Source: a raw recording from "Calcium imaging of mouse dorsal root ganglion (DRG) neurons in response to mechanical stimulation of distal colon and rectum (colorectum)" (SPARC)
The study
The authors remove mouse colorectum with its spinal nerves and DRGs still attached, keep it in warm Krebs solution, stimulate the colorectum mechanically and then chemically, and map which ganglion neurons respond.

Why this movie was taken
It is one of many recordings, collected ganglion by ganglion, and was not chosen for what it shows. It films the L5 DRG of a female mouse (25.9 weeks, saline group). VGLUT2 sensory neurons express GCaMP6f, brighter when calcium rises. The stimulus, judged from the file name, is probably graded colorectal distension (15 to 60 mmHg); onset times are not recorded. Only a small share of a ganglion's neurons serve the colon. Top: widefield fluorescence, reduced in size. Bottom: the same field, aligned, showing each spot's rise over baseline relative to its surroundings (black none, white 4%), lightly smoothed; it hides field-wide changes, and movement, focus shifts or debris can light it up. Rings or crescents there are probably dust. 175 frames cover about 35 s (timing inferred from this mouse's other recordings); one frame in 12 was kept, so brief events can be missed. Scale not recorded.

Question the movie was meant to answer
Do any neurons in this ganglion change their calcium signal during the recording, and if so where and when?

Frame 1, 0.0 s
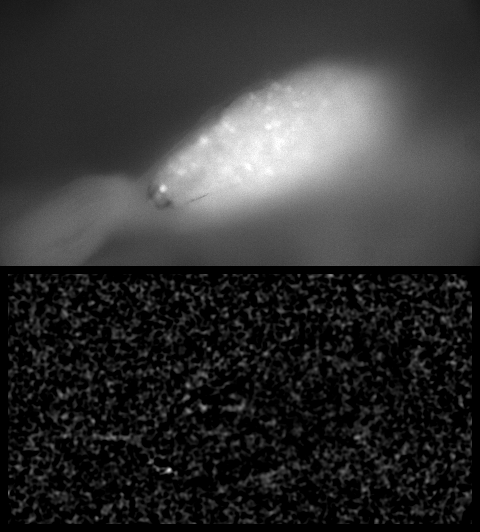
The L5 ganglion holds the cell bodies of sensory neurons that send one axon branch to peripheral tissue and another to the spinal cord. Here it is the bright, spindle-shaped swelling, tapering into a paler nerve or root. VGLUT2 marks the glutamatergic majority of these neurons, so GCaMP6f should report on most of them, although at L5 most probably serve the hindlimb and only a few the colon. In a colonic afferent, stretch of the gut wall opens mechanosensitive channels at the ending. Spikes travel to the ganglion, and if they invade the soma, voltage-gated calcium channels open and GCaMP6f brightens. Graded distension, if that is the stimulus, would separate low-threshold from high-threshold afferents.

At this moment the ganglion appears to be at rest. Individual somata stand out mainly along one flank and in the middle, against a haze from deeper, out-of-focus cells. Their steady brightness reflects indicator level, resting calcium and focus, so bright cells are not necessarily active ones. No soma rises clearly above baseline: the strongest relative signal borders the dark debris at the tapered end, suggesting slight movement, and the weak patches over the flank somata are too faint and irregular to call firing.

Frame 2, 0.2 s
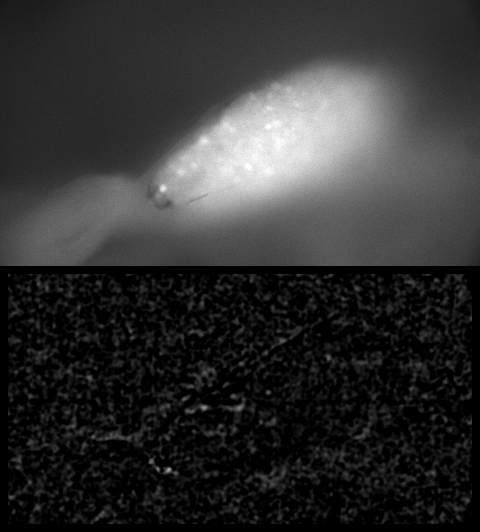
The L5 neurons still appear to be at rest, with no soma showing a convincing calcium rise over this 0.2 s. In a published version of this preparation a single spike usually lifts somatic GCaMP6f by more than 3% within 0.2 s (PMC6513768), so a large, fast response would probably be starting to show, although a weak or slow one would not.

The relative signal instead follows tissue borders: the ganglion's outer edge, the upper margin of the adjoining nerve or root, and the debris. The ganglion does not measurably move between the two frames, so these lines mean that it sits slightly off its baseline position, not that it is shifting now. Somata firing would give compact, cell-sized spots.

One candidate needs watching: a bright flank soma overlaps the stronger part of a faint, straight streak. That signal was already present at the start and extends beyond the cell on both sides, so it is probably a fixed mark on the optics lying across displaced tissue. The silence says nothing yet about colonic input, since the stimulus onset is unknown.

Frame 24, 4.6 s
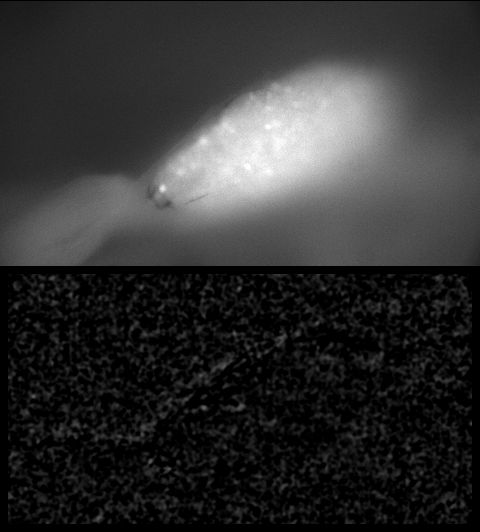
The L5 neurons remain quiet over these 4.4 s, with no soma showing a compact calcium rise that builds and holds across successive frames. Somatic GCaMP6f takes about 1 to 2 s to settle after spiking in this kind of preparation (PMC6513768), so a sustained spike train that invaded a soma should have been caught at this sampling. Small single-spike signals, or weak firing in deep cells, could still be missed.

The bright flank soma flagged earlier looks less like a responder. Its patch and the streak beside it persist with little change while the ganglion lies still, then weaken together at 4.6 s.

That weakening coincides with the first real movement: the ganglion, motionless until about 4.4 s, jumps by nearly a tenth of a soma's width, and a faint band appears along its outer flank. A pull through the spinal nerve as the gut is distended could do this, but so could bath flow or handling. The quiet up to here would fit colonic afferents with little resting discharge, a stimulus not yet applied, or few colonic neurons in focus.

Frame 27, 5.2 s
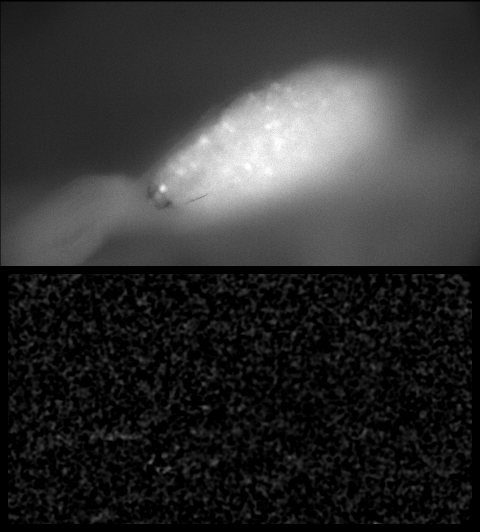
The L5 neurons still show no convincing calcium response while the ganglion stays in its new position. The outer-flank band fades within about 0.4 s, along with two faint patches just inside it, one over the bright flank soma. GCaMP6f in a somatic response would usually need 1 to 2 s to return to baseline (PMC6513768), so this fade is faster than expected of a spike-driven signal. The ganglion does not spring back; it moves a little further by 4.8 s and holds there. The patches therefore fade because the tissue has left the position in which they appeared.

By 5.2 s a faint line returns along the margin of the adjoining nerve or root, and the debris border brightens slightly. Signal from spikes travelling in axons would be expected within the nerve rather than along its edge, so this too is probably displacement. If distension has begun, it has not yet produced a detectable rise in any visible soma.

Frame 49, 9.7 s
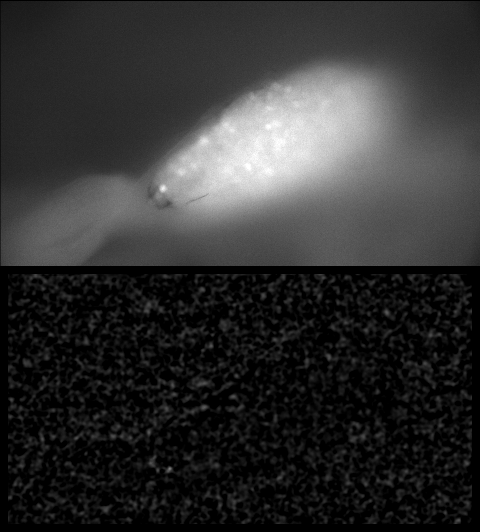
The L5 neurons stay quiet while the ganglion is held away from its starting position and then released. It lurches further near 6.0 s, holds with small tremors until about 9.3 s, and moves more than halfway back by 9.5 s. The whole excursion, from 4.6 s, lasts about 4.9 s, close to the 5 s pressure steps of a published version of this experiment (PMC6513768), so a distension step tugging on the attached nerve is a reasonable guess. Nothing here reports pressure, and bath flow or handling could also move the tissue.

The relative signal again belongs to edges: the nerve margin, debris border and thin dark fibre strengthen near 6.0 s and fade by about 7.4 s. A non-neuronal fibre cannot report calcium, so this is movement. The stretch around 8.2 to 8.9 s is the most useful, because the edge signals have nearly vanished and still no soma stands out.

By 9.7 s flank somata look slightly crisper and faint streaks return, one over the bright flank soma. The ganglion is again near its opening position, where the same signals appeared, which explains them better than firing.

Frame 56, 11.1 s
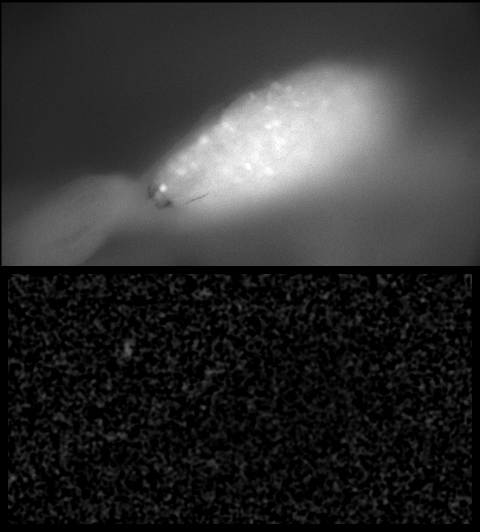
The L5 neurons remain without a convincing response, although the bright flank soma gives its most cell-like signal so far. A weak, compact spot stays over it from 9.7 to 10.9 s and nearly vanishes at 11.1 s. Those limits match the ganglion's position: it lies near its opening place from 9.5 to 10.9 s, with the streak's source beneath the flank again, and jumps away at 11.1 s. A second flank soma rises and falls with it. Displacement over a fixed optical mark is therefore a better explanation than a burst, whose somatic signal would usually outlast the jump.

The jump at 11.1 s comes about 6.5 s after the first one at 4.6 s and in the same direction. Repetition favours a common cause, such as a second distension step, over random jostling.

The strongest patch at 11.1 s lies in the bath outside the ganglion, where there are no somata. It drifts toward the nerve and is probably a floating particle. Nothing here yet indicates colonic drive reaching a visible soma.

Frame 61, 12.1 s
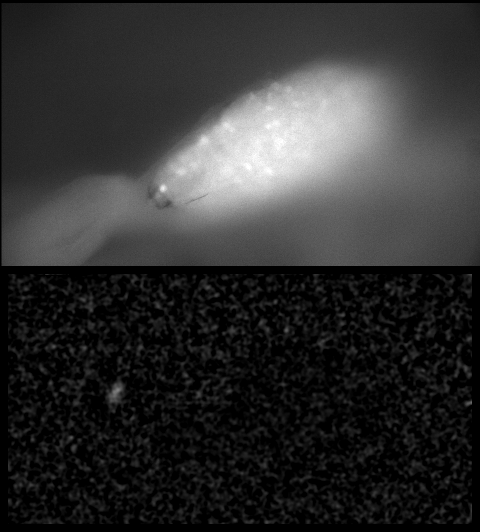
The L5 neurons stay quiet from 11.1 to 12.1 s while the ganglion makes its largest single shift so far. Within about 0.4 s it moves by roughly a fifth of a soma's width, and it then holds still from 11.5 s. No soma brightens at the onset or in the hold. A low-threshold colonic afferent would be expected to fire at the onset of a stretch, so if this shift is a distension step, no such cell is evident among the sharp somata.

The bright flank soma's weak spot does not return now that the ganglion has moved, which fits displacement rather than firing. The nerve margin and debris border are close to baseline, and the background flicker is lowest over the bright ganglion. A sustained rise of a few percent in a sharp soma should therefore be visible here; weak or deep activity remains harder to exclude.

The only clear signal lies in the bath, where it brightens while moving toward the nerve in uneven steps, as a floating particle would. The quiet still cannot separate absent stimulation from distension that fails to recruit the neurons in view.

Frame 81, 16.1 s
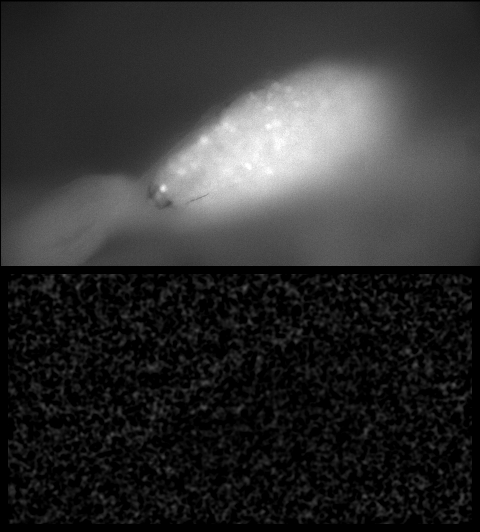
The L5 neurons stay silent through the cleanest stretch so far. The ganglion is held almost motionless in its displaced position until about 15.7 s, no soma shows a compact rise, and the bright flank soma, nerve margin and debris border stay near baseline. Movement is therefore unlikely to be hiding a strong response.

At 15.9 to 16.1 s the ganglion moves back toward its opening position, ending an excursion of about 4.8 s, nearly the same length as the first. Flank somata become slightly crisper with this return, which is movement rather than calcium entry.

If these excursions are distension steps, silence here is not surprising. In a published survey with this kind of preparation only 7 of 791 colorectal afferents lay in L5, and all seven were high-threshold (PMC6513768), so mild stretch may recruit no cell in this ganglion. Responders could also be out of focus or firing too weakly.

The travelling bath spot spreads into a crescent at 12.7 s and vanishes by 13.5 s, as expected of a particle leaving focus. Another faint spot beside the nerve at 14.1 to 14.7 s also becomes crescent-shaped, so it is probably debris too.

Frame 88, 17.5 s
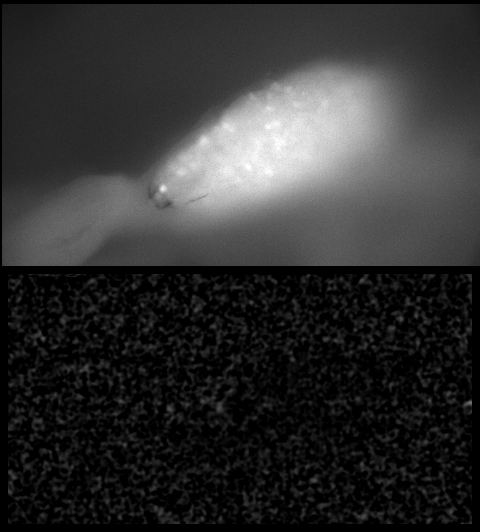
The L5 neurons still give no convincing calcium response, but the ganglion moves again, ending the clean stretch. After small jerks near 16.3 to 16.7 s, it rests part-way back toward its opening position, and a faint band forms along the nerve margin and ganglion flank around 16.9 to 17.1 s, then fades by 17.3 s. It follows tissue borders rather than spreading through the nerve as axonal spiking might. At 17.5 s the ganglion is thrown into a third excursion, about 6.4 s after the second, and the flank somata soften together.

That spacing makes chance bath flow less likely. Pressure steps of 5 s with short rests would give it, and the published protocol used such 5 s steps (PMC6513768).

One weak patch deserves watching: it appears just inside the flank, beside rather than over the bright flank soma, at 17.3 s and is still there at 17.5 s. An early calcium rise in a deeper neuron is possible, but the patch barely exceeds the flicker. It would need to grow into a compact, cell-sized signal to suggest recruitment.

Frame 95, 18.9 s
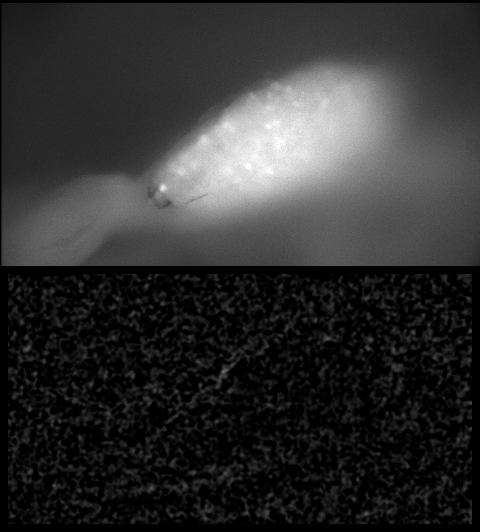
The L5 neurons still show no convincing calcium response while the ganglion is held in its third excursion. The weak patch flagged just inside the flank breaks up into thin streaks parallel to the flank by 17.7 to 17.9 s, and no compact, cell-sized signal remains there. A recruited neuron would be expected to brighten across its soma and hold or build under continued firing, so this was probably movement or flicker.

What builds instead, from about 18.1 s, is a thin line along the ganglion's outer border, brightest midway along the flank by 18.9 s. It lies at the capsule edge rather than over the flank somata. Those somata have lost about 5% of their contrast and do not recover by 18.9 s, which a sideways slide alone would not cause, so the ganglion has probably tilted or changed depth as well.

A faint elongated patch also appears just inside the upper border near the broad end, clearest at 18.1 to 18.5 s. No sharply focused soma is visible there, and its rise follows the shift, so the same tilt is likelier than a deep neuron beginning to fire.

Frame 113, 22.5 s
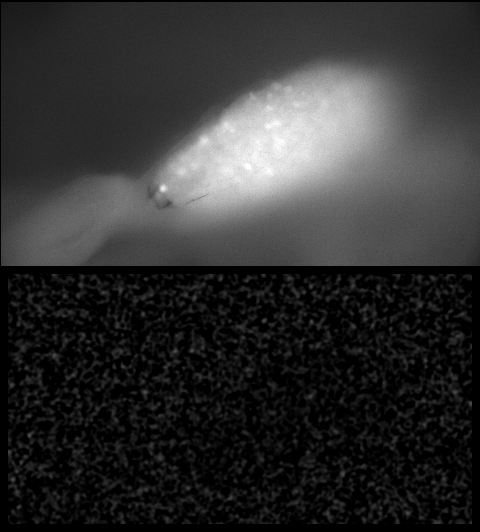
The L5 neurons give no clear response before the ganglion is released from its third excursion. It stays displaced until about 22.3 s and moves back by 22.5 s, roughly 5 s after it was thrown out. The border line fades by about 20.1 s, returns at 21.3 s with a short stretch of the nerve margin, and is gone at 22.5 s. By then flank and upper somata are crisper than at 18.9 s, so their silence is informative, though that of deeper cells is not.

The most cell-like signal is a small compact spot inside the broad end, below the faint upper-border patch. It lies over a visible soma, strengthens to about 1% by 21.9 s, and fades as the ganglion returns. A high-threshold afferent could rise in this way during strong distension. But the debris border, which cannot report calcium, also brightens through the hold, while the bright flank soma and the body beside the debris dim by about as much. One end gaining as the other fades fits a tilt better.

Three excursions of nearly equal length, about 6.5 s apart, make distension the probable cause of the movement, although pressure is not recorded.

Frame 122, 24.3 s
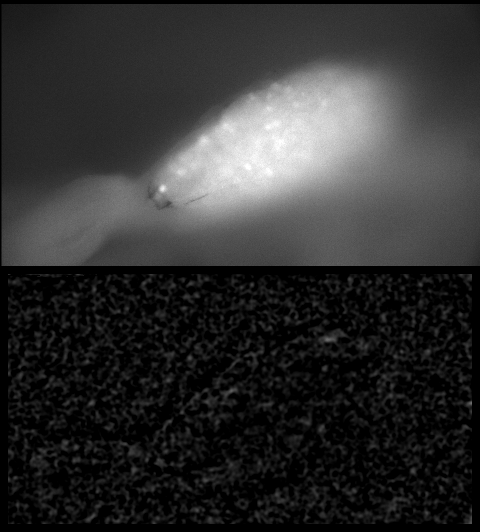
The L5 neurons remain quiet until about 23.7 s, and then the ganglion is displaced a fourth time without a convincing response. The shift begins at 23.9 to 24.1 s, again about 6.5 s after the previous one, which strengthens the case for a train of distension steps. By 24.1 s faint parallel streaks run along the flank, and they persist at 24.3 s. The flank somata lose about 5% of their contrast while interior somata stay almost as sharp, so the ganglion has probably tilted or shifted in depth rather than simply slid sideways. One streak crosses a flank soma but continues past it, so it does not look like calcium confined to that cell.

The brighter, elongated patch just inside the upper border near the broad end, present at 24.1 and 24.3 s, is in the place where one appeared during the third excursion. No sharply focused soma is visible there, and a return with the displacement makes movement likelier. A deep high-threshold afferent excited by each strong stretch would also repeat, however; its signal should become more compact and need not follow the debris border.

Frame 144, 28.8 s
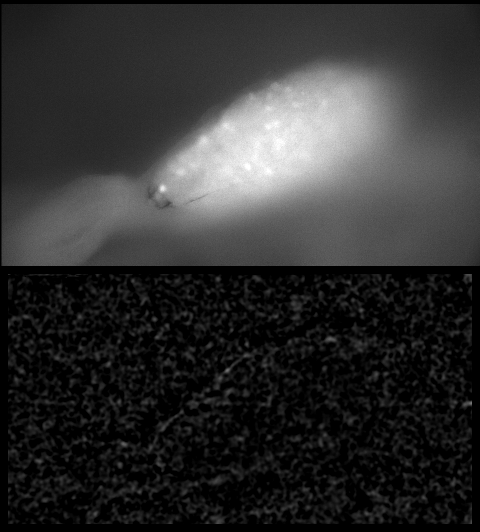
The L5 neurons still show no convincing calcium response while the ganglion is held in its fourth excursion. The line along its flank persists, and the debris border lights at 25.1 and 28.0 s. The patch near the broad end lasts about four seconds, spreads along the upper border by 28.0 s and fades by 28.8 s. The compact soma below it is again raised, by up to about 1.5%, more than in the third excursion. A high-threshold afferent could be graded like this, but the debris border also gains more this time and the flank somata lose contrast, so tilt remains likelier.

Two brief signals are harder to assign to movement, because the ganglion is steady then. A round, soma-sized patch beside a flank soma near the tapered end is faint at 25.9 s, clearest from 26.4 to 27.2 s and gone by 27.8 s. A small spot among the lower interior somata rises about 1.7% at 27.2 to 27.4 s and is gone by 27.8 s. Both lie in dark gaps rather than over bright somata. Brief firing in dim or deep neurons is possible, as is drifting debris, and both only just exceed the flicker.

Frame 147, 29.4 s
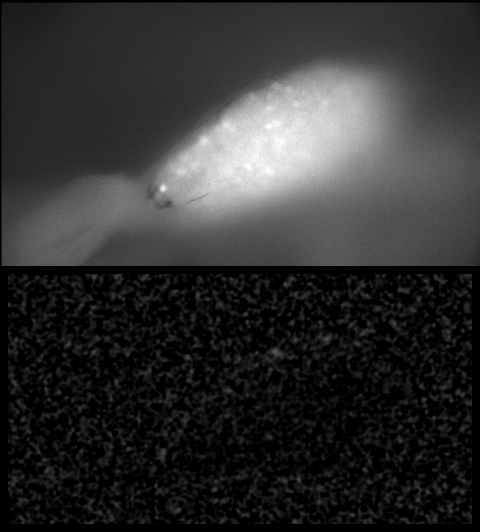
The L5 neurons still show no convincing response as the ganglion moves back from its fourth excursion. Most of the return happens between 28.8 and 29.2 s, about 5 s after the displacement began. The line along its flank breaks up by 29.0 s and is gone by 29.2 s, leaving no raised flank soma where it had run. This supports the earlier reading of that line as displacement.

A weak, diffuse patch emerges over the group of upper-flank somata by 29.0 s and is still there at 29.4 s. Firing at the release of stretch is possible in one of these cells, but the patch spreads beyond a single soma and does not clearly build. The upper-flank somata gain about 5% in contrast together at the return, so they have come closer to focus, which would brighten them without any calcium entry. A fainter spot over the bright body beside the debris at 29.2 to 29.4 s barely exceeds flicker and fits the same change. Recruitment would require the upper-flank patch to sharpen into one soma and hold while its neighbours stay level.

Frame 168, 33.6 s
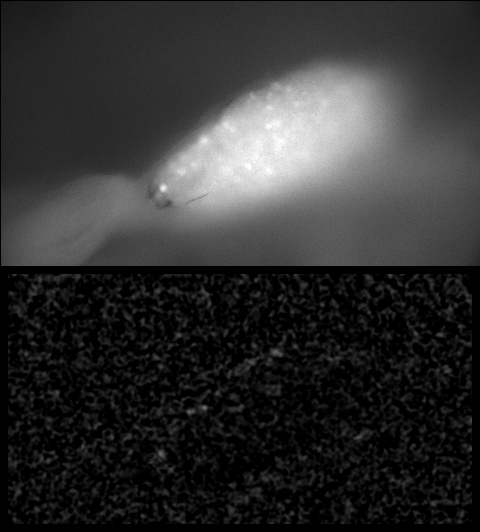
The L5 neurons give their most persistent candidate here, but still no convincing response. The weak upper-flank patch is elongated within a line along the flank at 30.2 and 30.8 s. That line has largely faded by 31.4 s, yet the patch remains and by 33.0 s is compact over one upper-flank soma while the edges are quiet. Low-rate firing could hold GCaMP6f slightly raised in this way. But the rise is only about 0.7%, several neighbouring upper-flank somata are also slightly higher than before 29 s, and the whole group has stayed crisper since then, so improved focus is likelier.

The small spot among the lower interior somata flickers again at 29.6 to 29.8 s, at about 1.5%. Repetition at one place favours a neuron over a passing particle, but the ganglion is jerking at that moment.

Between 33.0 and 33.4 s the ganglion slips further back toward its opening position. By 33.6 s the bright flank soma, a spot just beside it and the bright body next to the debris light up. The streak over the bright flank soma was there in that position before, so these signals need no recruitment to explain them.

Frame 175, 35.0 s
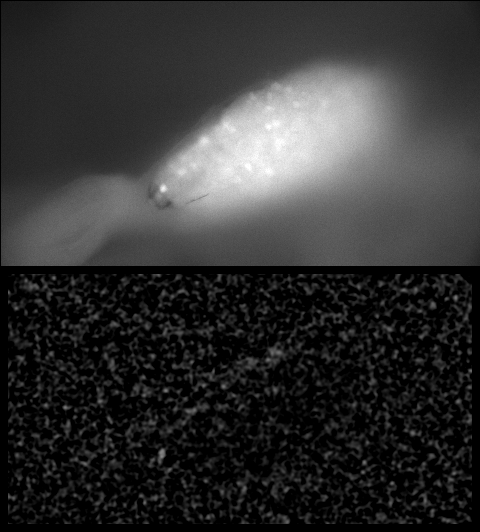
The L5 neurons end the recording without a convincing calcium response, and the upper-flank candidate fails its test. Its patch persists but does not rise alone: from 34.0 s a streak grows along the flank, and by 34.2 s it runs almost continuously from the debris to the upper-flank somata. The bright flank soma and the bright body beside the debris strengthen with it by 34.6 to 34.8 s. Separate neurons could be recruited together, but that would not light the border between them. The ganglion hardly moves sideways after 34.0 s, whereas flank and upper somata are at their crispest, so a slow change in focus or tilt is the likelier cause. At 35.0 s the signals look more diffuse, but flicker is higher across the whole field because the smoothing has fewer frames to draw on.

Weak firing in the upper-flank soma remains possible. Otherwise, no visible neuron shows a clear, sustained response over these 35 s. The ganglion's regular excursions suggest that the colon was distended, so its afferents here were probably few, out of focus or firing too little to load the soma with calcium. That would fit L5, which holds very few colorectal afferents (PMC6513768).

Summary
VGLUT2 sensory neurons in the L5 ganglion link peripheral tissue to the spinal cord. When stretch of the gut wall excites a colonic ending, spikes that invade the soma open voltage-gated calcium channels, and GCaMP6f brightens, usually by more than 3% per spike, then recovers within 1 to 2 s (PMC6513768).

No soma did so convincingly, although the ganglion itself moved in a regular pattern. It lay still until 4.4 s, then was displaced four times, beginning near 4.6, 11.1, 17.5 and 24.0 s, for about 5 s each. The 6.5 s spacing fits the 5 s distension steps of a published version of this experiment (PMC6513768). Another recording of this ganglion shows the same train, and in a named distension recording from an L6 ganglion neurons fire at the same spacing. Neither of two mucosal-flow recordings shows four such excursions. Distension was therefore probably delivered, although pressure is not recorded. The third and fourth excursions also lowered the contrast of flank somata by about 5%, as a tilt or focus change would. Lines along borders, and most weak signals over somata, followed these movements.

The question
No visible neuron shows a clear, sustained calcium change, so the movie answers the question only partly. The best evidence for silence is 11.5 to 15.7 s, when the ganglion was steady in its second excursion. At this noise level a brief 5% rise in a visible soma should have stood out, a 3% rise usually, and a 2% rise rarely. Three weak candidates remain: a compact soma in the broad end raised by about 1 to 2% in the third and fourth excursions; two brief spots near 26 to 27.5 s, one recurring at 29.6 to 29.8 s; and an upper-flank soma from 29.0 s, whose neighbours sharpen with it. Deep or blurred cells, weak firing, brief events between sampled frames and ganglion-wide changes cannot be excluded. This is not evidence that L5 lacks colonic afferents, but few were expected: 7 of 791 colorectal afferents in a published survey, all high-threshold (PMC6513768).

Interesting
1. The ganglion may record the stimulus mechanically. I am confident that the four excursions are regular and fairly confident that distension causes them, probably by passive pull through the nerve; the published bath contained nifedipine and indomethacin (PMC6513768), which should limit gut contraction, but its use here is not stated. A pressure trace recorded with the images would test this and give the missing step times.

2. The broad-end soma could be a high-threshold afferent, since it rises in the third and fourth excursions and more in the fourth. Confidence is low, because the non-neuronal debris border follows the same pattern. Repeated timed distensions with optical sectioning, a calcium-insensitive reference fluorophore and retrograde colonic labelling would separate firing from tilt. The spots near 27 s need the same test.

3. The small body beside the debris stays bright throughout, including at 0.0 and 35.0 s. It could be a neuron with high resting calcium after injury, a cell with more indicator, or fluorescent debris. Confidence is low. A neuronal marker, a membrane-integrity dye and a high-potassium challenge would tell these apart.

